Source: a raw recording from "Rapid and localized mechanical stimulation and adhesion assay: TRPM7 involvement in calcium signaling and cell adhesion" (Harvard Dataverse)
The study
The authors vibrate a soft gel beside human umbilical vein endothelial cells (HUVECs) with a glass probe and record intracellular calcium. One series varies the gel coating to vary adhesion; another compares siRNA against the channel TRPM7 with non-targeting siRNA.

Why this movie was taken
It is one of many recordings in the coating series, collected to compare coatings, and was not chosen for what it shows. The 20 kPa polyacrylamide gel has 5% of the normal fibronectin and no crosslinker (file label FN, read as the paper's "Low Fn"); no siRNA. Left: DIC. Right: same field, YPet/ECFP ratio of the Cameleon sensor (higher = more calcium), log scale: blue 1.5 or less, cyan 2.0, green 2.7, yellow 3.7, red 5 or more. Brightness follows sensor fluorescence; colour in dim areas is unreliable. 40x widefield, 37 °C; pixel size about 0.4 µm (inferred). 24 unevenly spaced frames over 480 s: every 30 s to 120 s, a pause, then 211 s onward at 4-10 s intervals, and every 30 s after 330 s. The probe was placed, briefly vibrated (about 207 Hz) and lifted during the pause between frames 5 and 6; this is not filmed and its position is not logged. Images are smoothed and background-subtracted, without bleach or drift correction.

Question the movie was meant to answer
Does the calcium ratio in the cell differ before and after the vibration, and if so where and when?

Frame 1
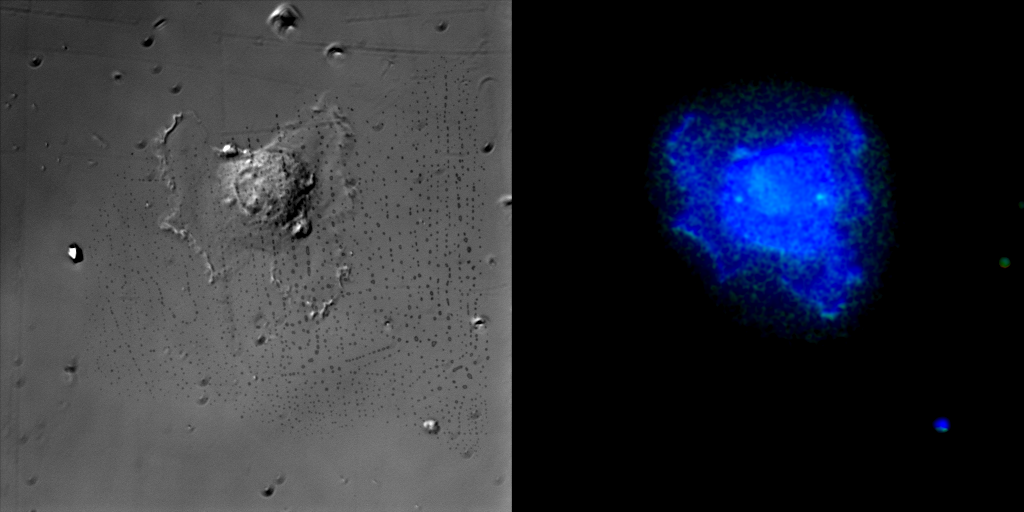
This is a single endothelial cell from an umbilical vein, a type that lines vessels and senses force, sitting on a soft gel with little fibronectin and probably holding on through relatively few integrin adhesions. Endothelial cells normally keep cytosolic calcium near 100 nM, with pumps exporting it or storing it in the ER. Stretching the membrane or cytoskeleton can open channels, TRPM7 being one candidate, and entering calcium can trigger further release from the ER. Calcium binding folds Cameleon, bringing ECFP and YPet together and raising the ratio. The experiment asks whether shaking the gel pulls on the adhesions hard enough to start such a signal.

For now the cell is at rest: Cameleon reads near the bottom of its scale throughout the well-lit cell body, with no wave or hot spot that I would trust. The ratio is slightly higher over the nuclear region, which may reflect a different sensor environment there rather than more calcium. The speckled values at the thin margin come from too little sensor to interpret. The cell has spread thin, ruffled lamellae around a tall, rounded centre with a few bleb-like bulges beside it, so it is attached but probably not strongly flattened. One frame cannot show whether this baseline is steady.

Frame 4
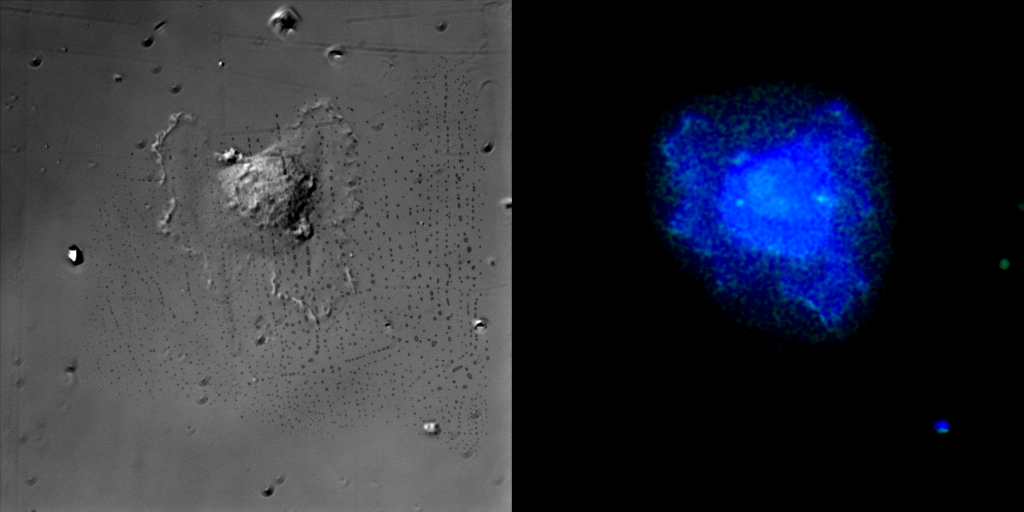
The cell holds its calcium steady before stimulation: over the first 90 s by the logged schedule, the Cameleon ratio in the cell body and lamellae stays near 1.6, with no rise, wave or oscillation. Pumping and storage are probably balancing a small resting leak, though a transient lasting only seconds could fall between frames. Two small spots flanking the nucleus have a slightly higher ratio; the right one persists, while the left one weakens whenever the fluorescence softens. Calcium puffs normally fade within about a second, so these are more likely trapped or aggregated sensor, or the small bulges at the edge of the cell body.

The margin is not at rest. The sensor-filled lamella creeps outward by roughly 1.5 to 3 µm along the left and lower sides, filling in the notch beside the lower lobe, while the upper edge gains nothing. The cell is therefore still spreading slowly despite the sparse fibronectin. Its ruffles redraw themselves as it does so: the lower-left one fades while the edges of the upper-right and lower lobes become more sharply outlined. This probably reflects actin polymerising and folding back where adhesion is weak. The higher-ratio fringes there come and go in dim, moving membrane, so I would not read them as local calcium entry.

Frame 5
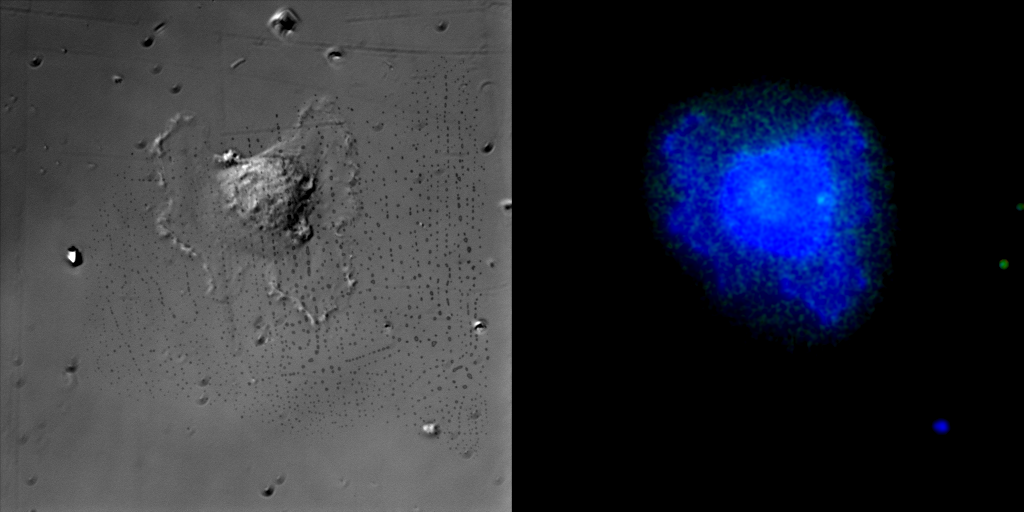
The cell is still holding calcium at its resting level before the vibration, 120 s in by the logged schedule: Cameleon stays near 1.6 across the cell body, with the same slight elevation over the nuclear region and no wave. Export and ER uptake are probably still matching the resting leak.

Of the two small spots beside the nucleus, only the right one remains. The left spot fades together with the higher-ratio fringes on the ruffles and the bulge at the upper-left of the cell body. Such scattered sites losing signal at once, as the fluorescence softens, points to a focus change rather than calcium being cleared from each.

The lamella keeps remodelling, and the ground it gained along the left and lower sides is held. The left ruffle now runs as a clearer, more continuous ridge toward the lower left, where it had faded, probably through renewed actin-driven folding, though focus could contribute here too.

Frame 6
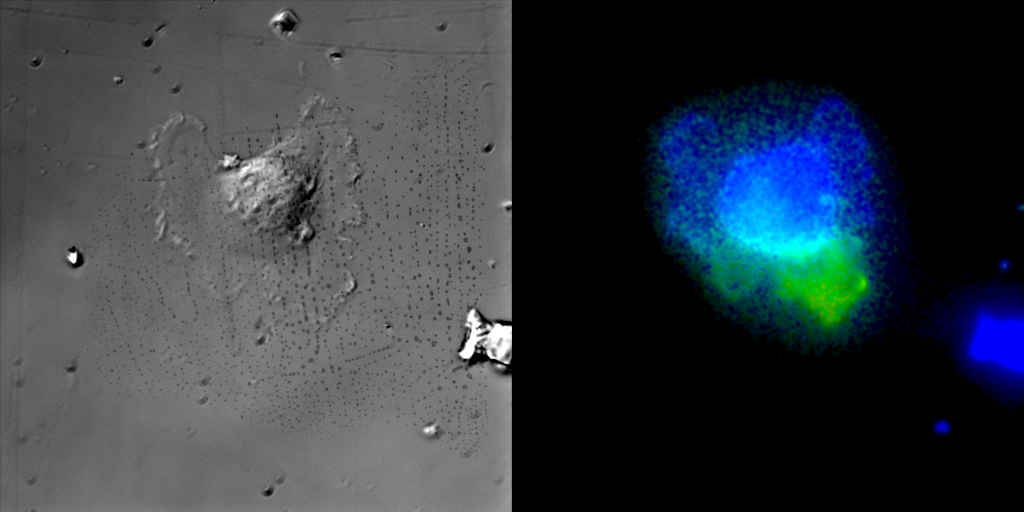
The cell now raises calcium in one region: the lower lamella, which was at baseline in the previous frame, has jumped from about 1.6 to a Cameleon ratio near 2.8, and close to 3 at its highest, in the outer half of the lobe. The ratio grades down to about 2 in the lower-left lamella and along the lower cell body, while the upper body and upper lobes stay within about 5% of rest. This is the local type of response, seen in about a fifth of HUVECs vibrated on fully coated gel (PMC3203865). One frame cannot show whether the signal is spreading or already retreating.

This is the sixth frame, so by the stated schedule it follows the pause at about 211 s, not 104 s. Vibration probably strained that side's adhesions and membrane, opening channels (TRPM7 is a candidate). In similar experiments gel strain was negligible at the far cell edge, and removing external calcium abolished most responses (PMC3203865). A thin lobe also gains concentration quickly from little influx. Spontaneous onset during the unfilmed gap remains possible. A new object lies about 45 µm beyond the lobe, on the responding side; it may be the lifted probe or debris, but it is much farther out than the 6 µm at which the probe is set.

The cell remains attached, but its lower ruffle has faded, through remodelling or a focus shift.

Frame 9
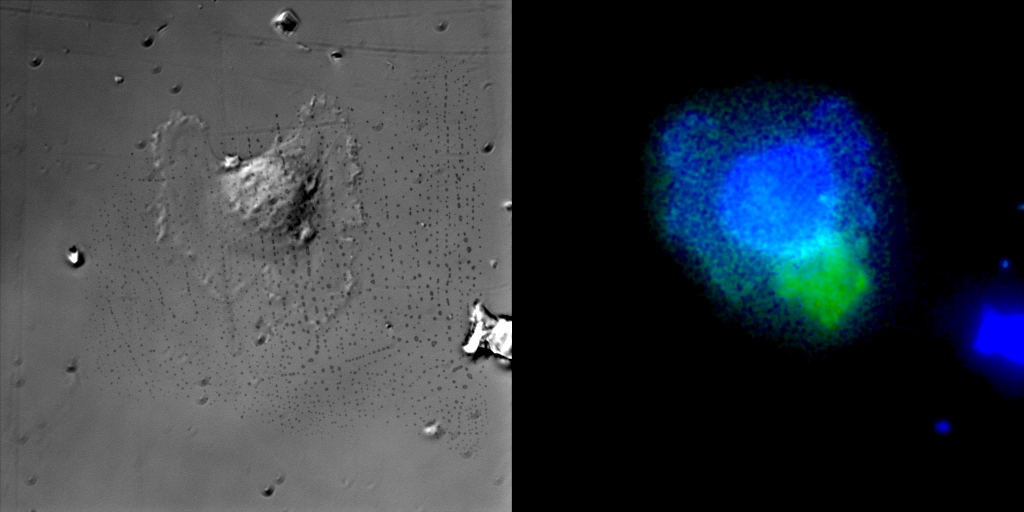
The cell first holds its local calcium signal near its top and then starts to clear it. By the stated schedule this runs from 211 to 230 s. Cameleon in the responding lobe stays near 2.7 to 2.8 until 220 s, then falls to about 2.5 by 230 s, and the raised band along the lower cell body shrinks toward the lobe's base. The decline is gradual, as expected once pumps and ER uptake outpace entry.

While the lobe holds, calcium still spreads weakly away from it. The right flank just above the lobe gains up to about 9% of its resting ratio within 5 s, and the lamella on the upper left reaches roughly 10% above rest at 220 s before falling. The upper body changes by no more than about 3%. The rise therefore fades with distance instead of being renewed, as expected if calcium diffuses and is buffered and pumped away with little regenerative ER release. In other HUVECs, blocking ER release turns cell-wide responses into local ones (PMC3203865), so weak ER recruitment would explain this pattern, though nothing here reports it directly.

The lobe stays well above rest, so some entry may continue there, and the cell has not retracted.

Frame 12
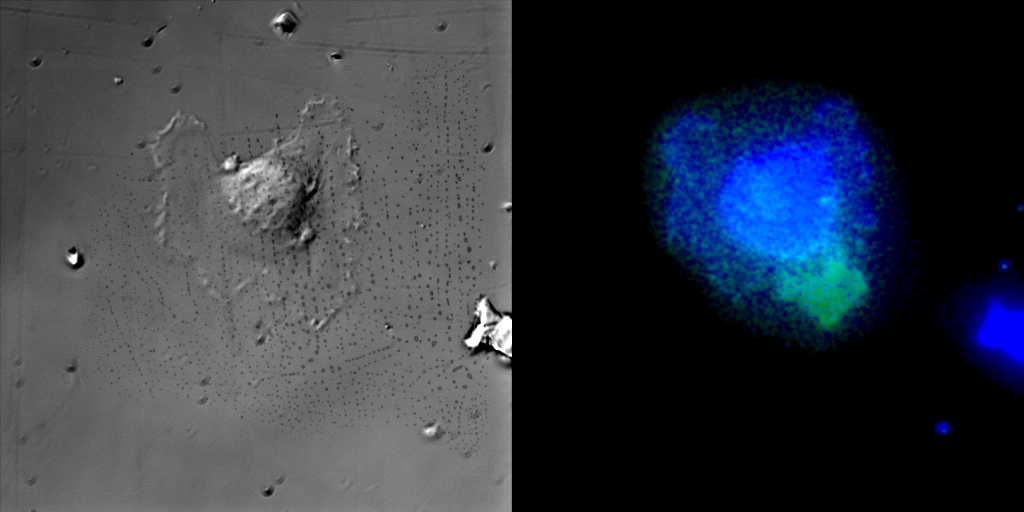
The cell keeps clearing its calcium, and the lobe is relaxing toward rest. Between 230 and 260 s by the stated schedule, Cameleon falls at each step in the responding lobe, from roughly 2.5 to 2.1, so by about 255 s the excess over rest is half of what it was at 216 s. The raised band along the lower cell body shrinks back to the lobe's base, and the upper body and upper lobes settle back near baseline.

The tip, middle and base of the lobe lose their excess at the same pace, and the raised zone does not widen as it fades. A single dose of calcium that merely diffused away should broaden with time. A steady shape fits better with local entry that is waning while pumps and ER uptake work throughout the lobe, though the thick cell body beside the base could also act as a sink.

The lobe's lower margin is now more sharply outlined, through ruffling or focus. The object beyond the lobe has slid by about 4 µm since it appeared while the gel around it stays still, so it is not anchored torn gel; a hovering probe or loose debris is more likely.

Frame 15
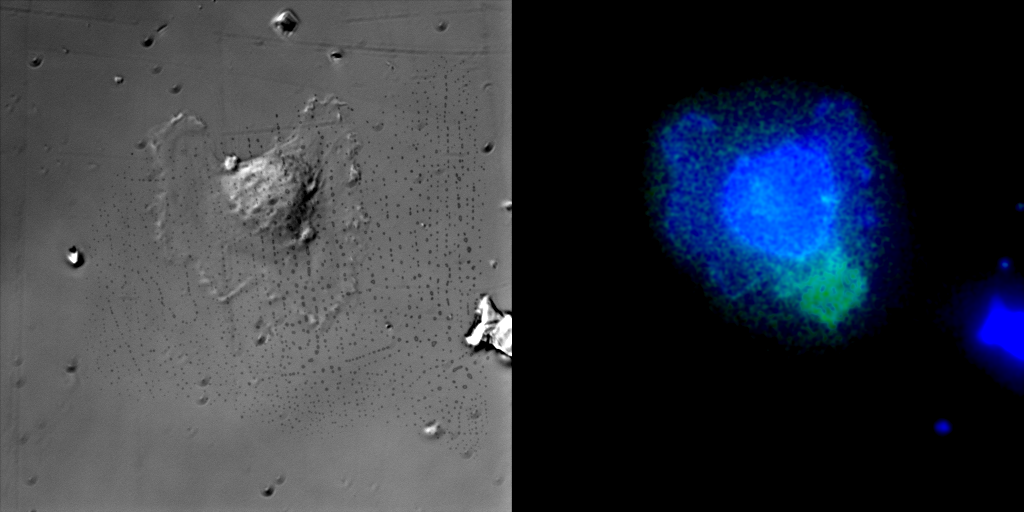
The cell interrupts its recovery with a small second rise in the responding lobe. By the stated schedule, Cameleon there falls to about 2.04 at 270 s, climbs to about 2.17 at 280 s, above its value at 260 s, and slips back to about 2.10 at 290 s. The tip, middle and base rise together, while the upper body and left lamella do not follow, so this is more than a change in focus or brightness across the whole cell.

The cell body and upper lobes remain near baseline, with the raised ratio still grading down where the lobe meets the body. A rebound this brief and this local suggests that a little more calcium entered, or was released, in the lobe for some seconds before removal took over again. Renewed opening of mechanosensitive channels, store-operated entry or a small ER release could each supply it; this recording cannot separate them.

The lower-left ruffle is again more continuous while the lobe's lower margin has lost its sharp outline, through remodelling or focus. The lobe's sensor-filled area has not clearly retracted.

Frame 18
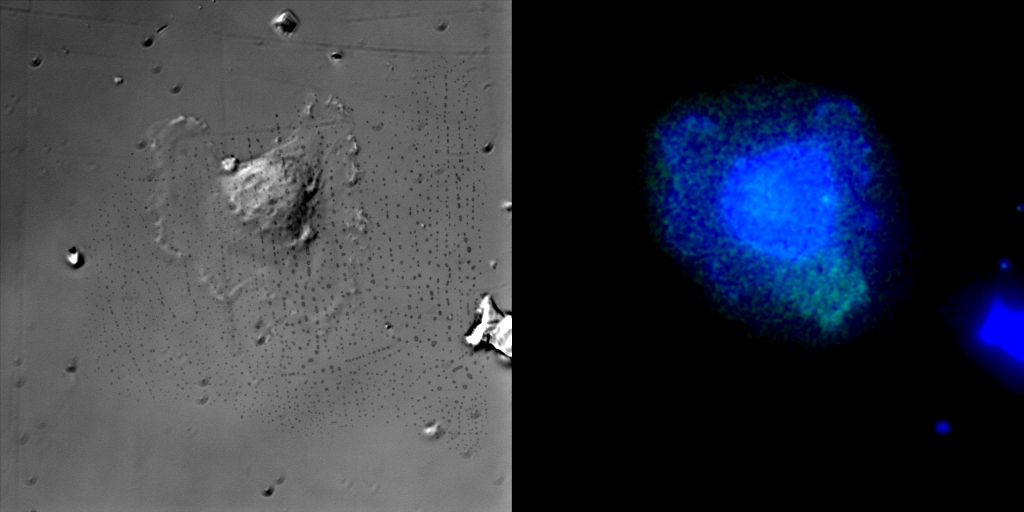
The cell has resumed clearing calcium from the responding lobe. Over the 30 s from 290 to 320 s by the stated schedule, Cameleon there falls step by step from about 2.1 to 1.84, roughly halving what was left above rest, and the raised band at the base weakens too. The lobe remains above the other lamellae, so recovery is incomplete.

The cell body and upper lobes stay near baseline, which again suggests local pumping and ER uptake with little regenerative release. The raised zone still does not widen as it fades, so entry has probably waned as channels close or membrane reseals, letting removal win. The lobe's fluorescence dims slightly as well, as it does when Cameleon loses calcium and its YPet emission falls, so thinning need not be involved.

The left ruffle is now more continuous while the lower-left one fades, through remodelling or focus. The lobe's sensor-filled outline holds, with no clear retraction or detachment.

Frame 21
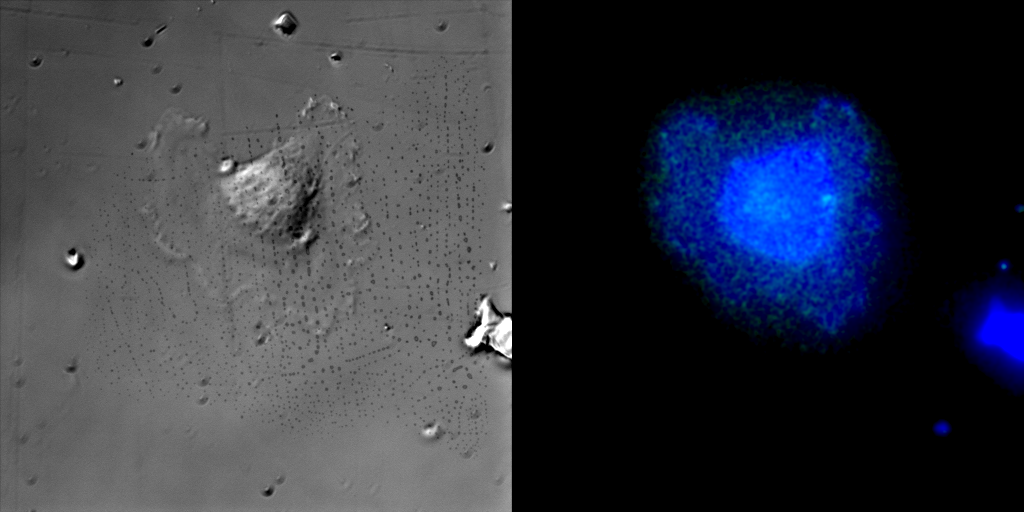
The cell has now cleared nearly all the extra calcium from the responding lobe, so the local response looks fully reversible. The schedule places this frame at 390 s, 70 s after the previous note and three minutes after the raised lobe was first seen. Cameleon there is about 1.80 at 330 s, 1.66 at 360 s and 1.59 at 390 s, when the lobe matches the other lamellae. The frames are now further apart, but the fall is smooth rather than a sudden drop.

At the end the tip is at rest while a faint rise of a few percent remains at the base beside the cell body. The body does not rise as the lobe empties, which fits removal within the lobe or dilution into a larger volume.

Recovery argues against a lasting membrane tear; entry has probably stopped through channel closure or resealing, and pumps finished the job. The left ruffle fades through remodelling or focus, while the sensor-filled lamella along the lower left keeps edging outward, so the cell is not retracting.

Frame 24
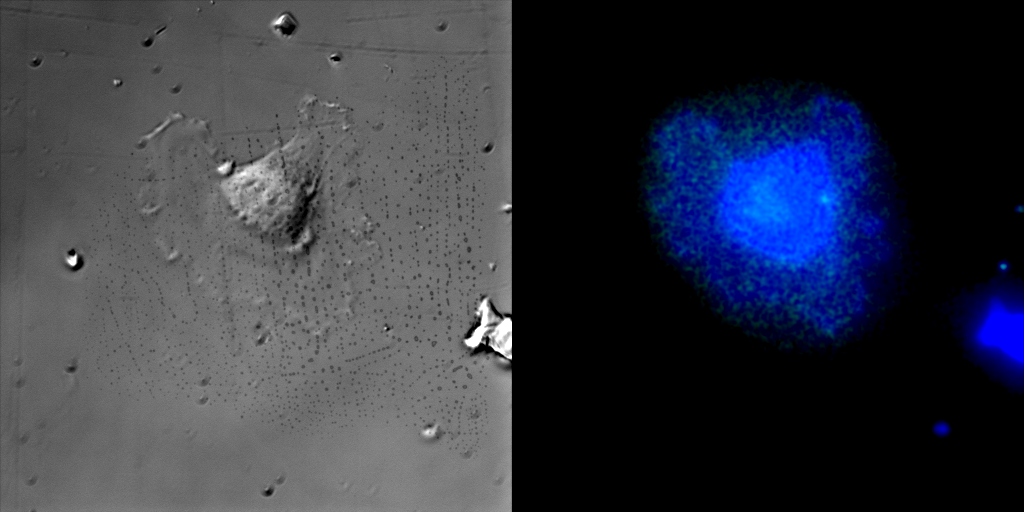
The cell now holds calcium at its resting level, and the response is over. Over the last 90 s by the stated schedule, Cameleon in the lower lobe stays near 1.55 to 1.6, like the other lamellae. The faint rise at its base can no longer be told from the scatter between frames. No further rise or oscillation appears, so removal is probably again matching a small leak, with no sign of continuing entry.

So the ratio differs before and after vibration mainly in the lower lobe and adjoining body, already raised at 211 s, highest at 211 to 216 s among the filmed frames, and back near rest by 390 s. Onset fell in the unfilmed gap of about 90 s, and a higher earlier peak could have too, so vibration is the likely trigger, not a proven one.

The margin keeps remodelling: the upper-left ruffle gathers into a continuous ridge while the right-hand ruffles fade. Nearby debris stays sharp, which favours actin turnover over focus. The cell has gone on spreading: its sensor-filled lamella now reaches roughly 6 to 11 µm further along the left and lower-left sides than at the start, although the tip of the responding lobe has gained little.

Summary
This endothelial cell keeps cytosolic calcium low by balancing a small leak against pumping and ER uptake, and Cameleon reports the balance. In the five frames before vibration the ratio stays near 1.6 while the ruffles remodel and the left and lower margins creep outward.

In the first frame after the pause (labelled 104 s, 211 s by the schedule), the lower lobe reads about 2.8, grading down into the adjoining cell body. The lobe stays near this level to 220 s while a weak rise, up to about 10% of rest, reaches the right flank and the upper-left lamella; the upper body barely changes. The lobe's excess halves by about 255 s. A small local second rise, from about 2.04 to 2.17, interrupts the fall at 280 s. The lobe is close to rest by 390 s (labelled 417 s) and stays there to 480 s.

Vibration probably let calcium in locally through strained membrane or channels, and removal won as entry waned. In similar HUVECs removing external calcium abolished most such responses, and blocking ER release left mainly local ones (PMC3203865). The movie cannot identify the channel or show ER release. The cell does not retract; its lower-left lamella ends roughly 6 to 11 µm further out than it began.

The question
Yes, the ratio differs, but locally and temporarily. It is raised in the lower lobe and adjoining lower body and lamella, already so at 211 s, and returns almost to rest by 390 s. The frames labelled 0 to 83 s show the baseline, 104 to 397 s the raised lobe, and 417 to 480 s recovery.

The movie answers "where" clearly and "when" only partly, because onset falls in the unfilmed gap, and an earlier, higher peak could too. Attribution to vibration is likely but unproven: the probe position is not logged, placing or lifting it could also act as a stimulus, and there is no unvibrated control. In another recording from this dish, an unvibrated neighbour's ratio jumped from about 2.7 to 4.7 between 30 and 60 s, before any vibration, so spontaneous rises do occur. One cell says nothing about coating or TRPM7.

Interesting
1. The lobe stays above the body for at least 100 s, and the raised zone does not widen as it fades. A single dose spreading by diffusion should broaden, so waning local entry is more likely, though the thick body beside a thin lobe complicates this. I am confident of the gradient, less so of its cause. Removing external calcium or quenching a dye with manganese after vibration would test for entry; an ER marker would test for sparse stores.

2. Calcium rises a second time, briefly and only in the lobe, at 280 s. The change is small but several times the scatter before vibration, so I am fairly confident of it, not of its cause. Renewed channel opening, store-operated entry or a small ER release could explain it. Faster imaging of many cells, with and without an Orai blocker, would help to separate these.

3. The responding lobe's ruffled edge is well defined before vibration, weaker by 211 s and faint from about 320 s, although its sensor-filled area persists. Calcium-activated gelsolin or calpain could dismantle actin there, but left and right ruffles also fade, at other times, while the cell spreads. Ordinary turnover, or folds flattening as the lamella extends, is at least as likely. Confidence is low. LifeAct imaging with sham-stimulated and calcium-chelated cells would separate these.

